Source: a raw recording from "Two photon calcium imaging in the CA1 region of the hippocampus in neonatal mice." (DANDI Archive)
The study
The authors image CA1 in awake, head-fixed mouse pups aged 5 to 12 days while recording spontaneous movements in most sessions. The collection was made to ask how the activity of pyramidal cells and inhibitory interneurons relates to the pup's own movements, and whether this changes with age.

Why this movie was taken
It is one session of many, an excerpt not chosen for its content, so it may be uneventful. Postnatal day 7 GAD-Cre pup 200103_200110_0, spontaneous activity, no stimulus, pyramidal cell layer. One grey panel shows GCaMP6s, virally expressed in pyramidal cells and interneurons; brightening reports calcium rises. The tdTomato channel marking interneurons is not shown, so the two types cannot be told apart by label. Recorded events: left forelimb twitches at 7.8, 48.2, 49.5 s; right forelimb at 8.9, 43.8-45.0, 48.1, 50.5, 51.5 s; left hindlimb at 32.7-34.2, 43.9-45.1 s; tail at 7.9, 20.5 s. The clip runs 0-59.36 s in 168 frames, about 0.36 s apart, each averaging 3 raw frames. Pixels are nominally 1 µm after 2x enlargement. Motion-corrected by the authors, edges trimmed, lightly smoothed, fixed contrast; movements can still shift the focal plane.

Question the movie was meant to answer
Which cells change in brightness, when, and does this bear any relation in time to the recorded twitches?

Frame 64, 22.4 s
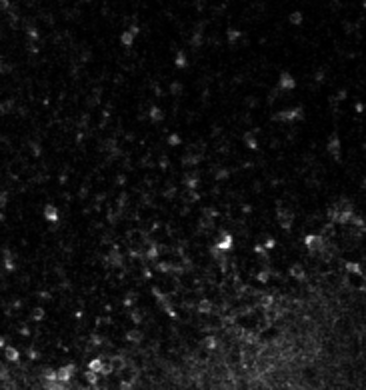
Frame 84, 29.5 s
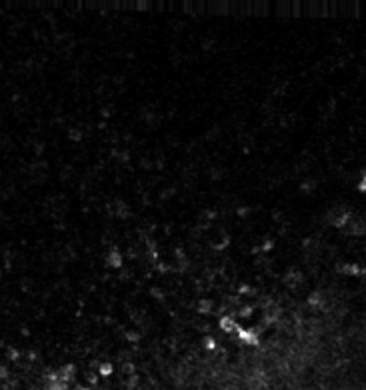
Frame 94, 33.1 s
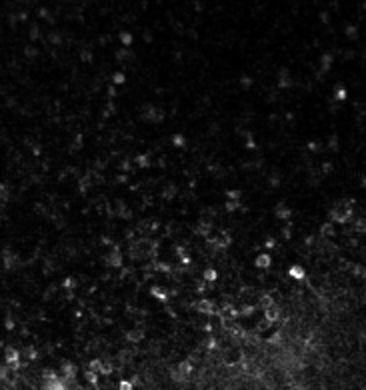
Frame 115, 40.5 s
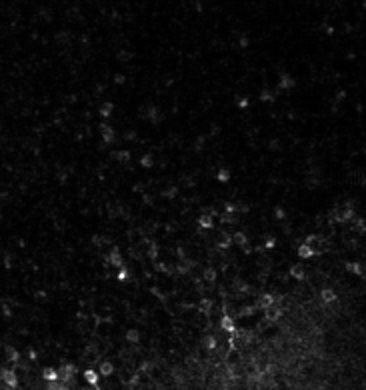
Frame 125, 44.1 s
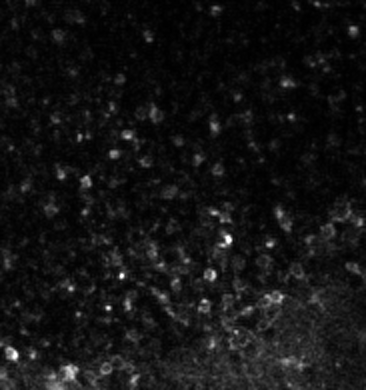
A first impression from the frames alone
A branched neuropil neuron fires mainly when the pyramidal layer is fading or quiet. Seen: the two trunks relight together near 20.3, 37.0, 48.7 and 53.7-54.4 s, and weakly at 35.5 s. The 37 and 54 s events fall while the layer is running down. The 48.7 s event comes just after a dip. Through the broad waves at 8.2, 33.8, 44.1 and 51.9 s the structure is not obvious. The lit arbor looks longer at 20.3 and 54.0 s than at 37.0 s, so the strength of invasion may vary. Inference: this could be a dendritic-layer interneuron with separate drive, inhibited or silent during waves and released as they end. The layer's decline begins before it lights, so it is not shown to end the waves. Two coupled cells or a pyramidal dendritic arbor remain possible.

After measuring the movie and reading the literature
A branching neuron not recruited by population waves
In a week-old mouse pup's hippocampus, one branching nerve cell lit up five times in a minute, never at the peaks of the six shared waves of activity, unlike most active cells nearby, but five events are too few to show that it avoids the waves rather than firing at random.

The tests that would settle the interpretation, namely the full session, the tdTomato label and a z-stack, cannot be run on this clip; and the main test of wave avoidance came out against it. Zero of five arbor onsets fall in wave windows, but these cover only 25-32% of frames, so random timing would often do the same (p 0.15-0.32).

What is seen is solid but small. A structure with two or more thick trunks and long beaded branches lies at the lower edge of this P7 CA1 field. Its branches flash together in five of five events, at 20.3, 35.5 (weak), 37.0-37.7, 48.3-48.7 and 53.7-54.0 s, and fade within about a second. Neighbouring somata are unchanged across all five onsets and the tissue barely shifts. It is dark at population peaks, with or without background subtraction; the slight excess at 51.5 s is the tail of an earlier event.

The projection, averaging and excerpting could not have made these flashes: they appear in single displayed frames, on several consecutive frames. Averaging three raw frames limits timing to about 0.36 s, which blurs the comparison with twitches. Excerpting could easily have produced the apparent phase, because one minute gives five events and six waves. The first reader and I also chose the cell and the slope statistic after seeing the movie.

Comparison with other cells is more favourable. Most active somata start during rises; none of 141 has so low a preceding slope, and random draws from 664 soma onsets almost never do, although those draws ignore clustering. So this neuron was not recruited as the somata were. Missing the waves is not unique: 4 of 48 frequently active somata also had no wave-time onset. A preference for wave ends is only marginal: slope p 0.036 over 2 s but about 0.1 over 3 s; four of five onsets 1-3.2 s after a peak, p 0.036, or 0.083 without the weak event. Brightness of the layer at onset is average (p 0.46), and three of six waves are followed by nothing within 3 s. Two onsets coincide with twitches, which chance also allows (p 0.11-0.22).

No similar arbor appears in five other movies, and 2 of 214 somata there share the phase.

Cell type, inhibition and release are untested; a pyramidal arbor remains possible. The nearest opened work is the review stating that adult OLM interneurons fire only late in ripples. What remains new is one unidentified P7 example. The source paper passages read report averages and somatic ROIs.

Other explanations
1. Low-rate cell firing independently of the waves. For: p 0.15-0.32 for missing the waves, level p 0.46, 3 of 6 waves followed by nothing. Against: preceding slope and post-wave clustering at p about 0.03-0.1, uncorrected. About 0.55; currently as good as or better than a phase preference.
2. Twitch-driven cell. For: 2 of 5 onsets lie within 0.24 s of a twitch (20.26 against 20.5 s; 48.34 against 48.1-48.2 s), and the 20.26 s frame starts before its twitch. Against: coincidence p 0.11-0.22; the other three onsets follow by 2.2-4.3 s from twitch start; other twitches bring no event. About 0.12.
3. Pyramidal dendritic arbor. For: a nearby soma (x 227, y 323) lights branches running into the same neuropil at 34.5 and 45.9 s. Against: that soma does not follow the arbor (r 0.01), and the arbor spreads over more than 100 µm in one plane from several trunks. About 0.35. Not decidable without tdTomato.
4. Two coupled cells: the two trunks never separate in 5 events but their junction is not resolved. About 0.1.
5. Axial shift: would alter neighbouring somata, which did not change. About 0.03.
6. Masking by bright neuropil: the unsubtracted trace is also near its median at five peaks. About 0.03 for main-sized events; a small event like that at 35.5 s could be missed in a wave, which is untested.

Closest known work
Nearest: PMC3644622 (opened, passages), a review stating that adult CA1 OLM interneurons are silent in the fast ripple and fire only toward the end of the sharp-wave ripple. Same: silent in the population event, firing late. Differs: adult, identified cells, events of about 100 ms; here P7, unidentified, events of seconds. What is left as new: one unidentified example at P7, in vivo, not shown to be a rule.
PMC7548694 (opened, passages): model with unidentified anti-ripple interneurons, silent in ripples and tonic outside. Differs: model; this arbor is mostly dark between waves too.
PMC9363116 (source, opened): same preparation, average interneuron co-activation after movement; no single counter-phase cell in passages read.
PMC6428725 (opened, passages): dendritic calcium in adult oriens/alveus interneurons with spreading and local events. Same: horizontal arbors; differs: adult, locomotion.
PMC11501041 (opened, passages): adult interneurons and pyramidal synchrony; no neonatal counter-phase cell in passages read.
PMC5572250 (search result only, not opened): review of early hippocampal network activity.

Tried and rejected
Lagged correlation of arbor onsets with population: weak, at most 0.26 among the lags listed, 1.8-2.8 s after the population. Zero-lag correlation -0.11, uninformative. Population slope at the onset itself (p 0.095) and crude deconvolution (p 0.125): not significant. Soma-onset rate at arbor onsets: low-side p 0.14. Wave avoidance against random timing: p 0.15-0.32. Twitch coincidence: p 0.11-0.22. Parent-soma search by pixel correlation: strong hits only on the arbor's own far branches; best elsewhere 0.53 at a speck. Wrong coordinates for the neighbouring trunk soma in a check, corrected in a check.

